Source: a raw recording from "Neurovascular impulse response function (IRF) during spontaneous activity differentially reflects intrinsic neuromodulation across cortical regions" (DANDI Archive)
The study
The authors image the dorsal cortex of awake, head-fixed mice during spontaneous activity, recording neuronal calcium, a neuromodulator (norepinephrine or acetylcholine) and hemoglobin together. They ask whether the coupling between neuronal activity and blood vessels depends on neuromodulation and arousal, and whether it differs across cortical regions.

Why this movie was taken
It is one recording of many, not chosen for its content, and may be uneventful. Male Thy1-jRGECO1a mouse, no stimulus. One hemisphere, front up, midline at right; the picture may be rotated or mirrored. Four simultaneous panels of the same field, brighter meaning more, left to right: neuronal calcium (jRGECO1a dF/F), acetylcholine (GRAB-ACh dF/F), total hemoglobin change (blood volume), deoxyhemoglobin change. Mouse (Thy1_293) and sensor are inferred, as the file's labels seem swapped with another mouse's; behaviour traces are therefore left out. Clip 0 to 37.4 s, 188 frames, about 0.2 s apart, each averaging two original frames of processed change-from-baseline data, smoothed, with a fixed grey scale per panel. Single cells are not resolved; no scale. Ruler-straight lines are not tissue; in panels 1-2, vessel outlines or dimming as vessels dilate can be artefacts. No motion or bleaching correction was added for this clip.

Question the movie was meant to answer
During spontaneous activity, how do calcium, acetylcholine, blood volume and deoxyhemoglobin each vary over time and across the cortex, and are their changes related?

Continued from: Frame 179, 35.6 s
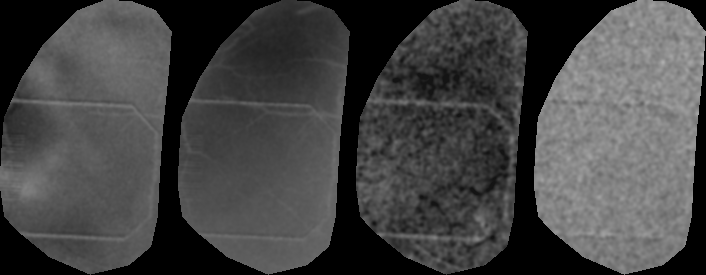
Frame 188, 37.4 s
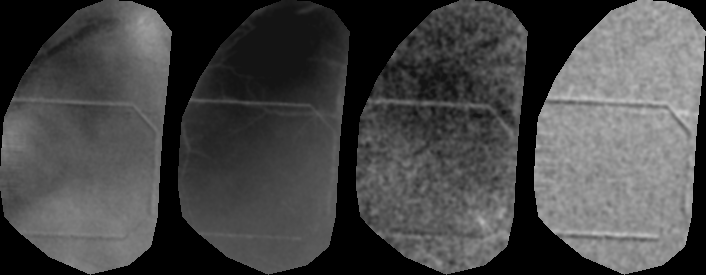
The cortex ends the clip divided: lateral and posterior cortex keeps firing and gains blood, while frontal cortex loses acetylcholine and stays poorly filled. Pyramidal firing strengthens in lateral-central, probably somatosensory, cortex at 36.0 s and broadens laterally and posteriorly by 36.6-36.8 s. A brief anterolateral frontal flare at 36.4 s gives way to low calcium, and a medial frontal focus appears by 37.4 s.

Blood recovers slightly everywhere at 36.0 s, so that step cannot be assigned to the earlier lateral flare. By 36.8 s the gain is confined to lateral, central-lateral and posterior cortex, about 0.8 s after the 36.0 s firing there, while frontal cortex stays low. Local coupling therefore survives low acetylcholine here. The frontal flare brings no clear filling within 1 s, and the medial focus is too recent to test.

Acetylcholine sinks until frontal cortex reaches the bottom of the display scale, hiding any further fall; low blood there cannot cause this, so release is probably waning. Deoxyhemoglobin rises modestly to 36.8 s, then eases, nearly uniformly, without washout confined to the lateral filling.

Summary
Pyramidal firing, acetylcholine and vessels rise and fall together across bouts, at different speeds and spatial scales. Firing shifts between cortical patches within a few tenths of a second. Acetylcholine can jump 3-4% in 0.2 s with cortex-wide firing but drains over seconds and more diffusely, probably with arousal. Where firing is locally strong, vessels usually fill about 0.6-1 s later.

The cortex starts quiet, activates from about 1 s, dilates by 2.0 s, and returns toward quiet by 7.6 s. A partial recovery fails by 11.4 s. The strongest bout runs from about 13 to 17.6 s: firing spreads from posterior to central and motor cortex, and at 15.8 s the arteriolar tree is engorged, acetylcholine is near its peak and deoxyhemoglobin is low. Acetylcholine then drains, interrupted by short reactivations near 21.0, 24.6, 29.2 and 33.6 s, and vessels constrict after each. By 37.4 s frontal cortex is low in acetylcholine and blood while lateral and posterior cortex still fires. Bleaching may contribute to acetylcholine's slow decline, but not readily to its brief rebounds.

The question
The movie answers partly. Once the hemisphere-wide signal is removed, local blood volume follows local calcium by about 1 s (correlation about 0.4, well above chance), but shows no reliable relation to local acetylcholine. Examples are 14.4-15.8, 16.4-17.6 and 32.2-34.2 s. The shared part is less orderly: mean blood volume correlates with mean calcium over a broad range of leads and lags, and vessels sometimes fill before broad firing (12.2 s) or without an acetylcholine rise (28.4 s). This resembles the local and arousal-linked global components described in awake mouse visual cortex (PMC4922613). Coupling is uneven; frontal bursts at 21.8 and 36.4 s bring no clear filling.

Deoxyhemoglobin is nearly uniform and opposes calcium and blood volume. Probable veins swing about 30% more than tissue in it, as oxygenation changes would produce. But it changes about as early as calcium and by more than blood volume, so dilation-driven washout is not the whole story; flow or artefact may add. One clip without behaviour cannot establish that acetylcholine causes dilation.

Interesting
1. Acetylcholine swings about twice as much in frontal as in posterior cortex. Frontal cholinergic drive or clearance may differ. Low confidence: the gradient recurs in another recording of this mouse but not in two other mice, so sensor expression or optics in this animal may explain it. Test with a ligand-insensitive sensor, and by imaging cholinergic axon calcium in both regions.

2. During the strongest bout, arterioles fill from posteromedial cortex forward and laterally beyond the firing (15.2-16.2 s). Dilation may be conducted along vessel walls. Low confidence, since firing also moved forward and basal forebrain drive could dilate vessels widely. Test by focal optogenetic stimulation while measuring vessel diameters, with and without endothelial conduction blocked.

3. The frontal edge is drained of blood from about 14.0 to 16.8 s, lowest at 15.4 s, while acetylcholine is near its highest and neighbouring arterioles fill. This could be noradrenergic constriction or blood diverted to active cortex. Low to moderate confidence, because it happened once and low absorption could inflate the sensor there. Test with two-photon diameter and flow measurements, norepinephrine imaging and local adrenergic blockade.

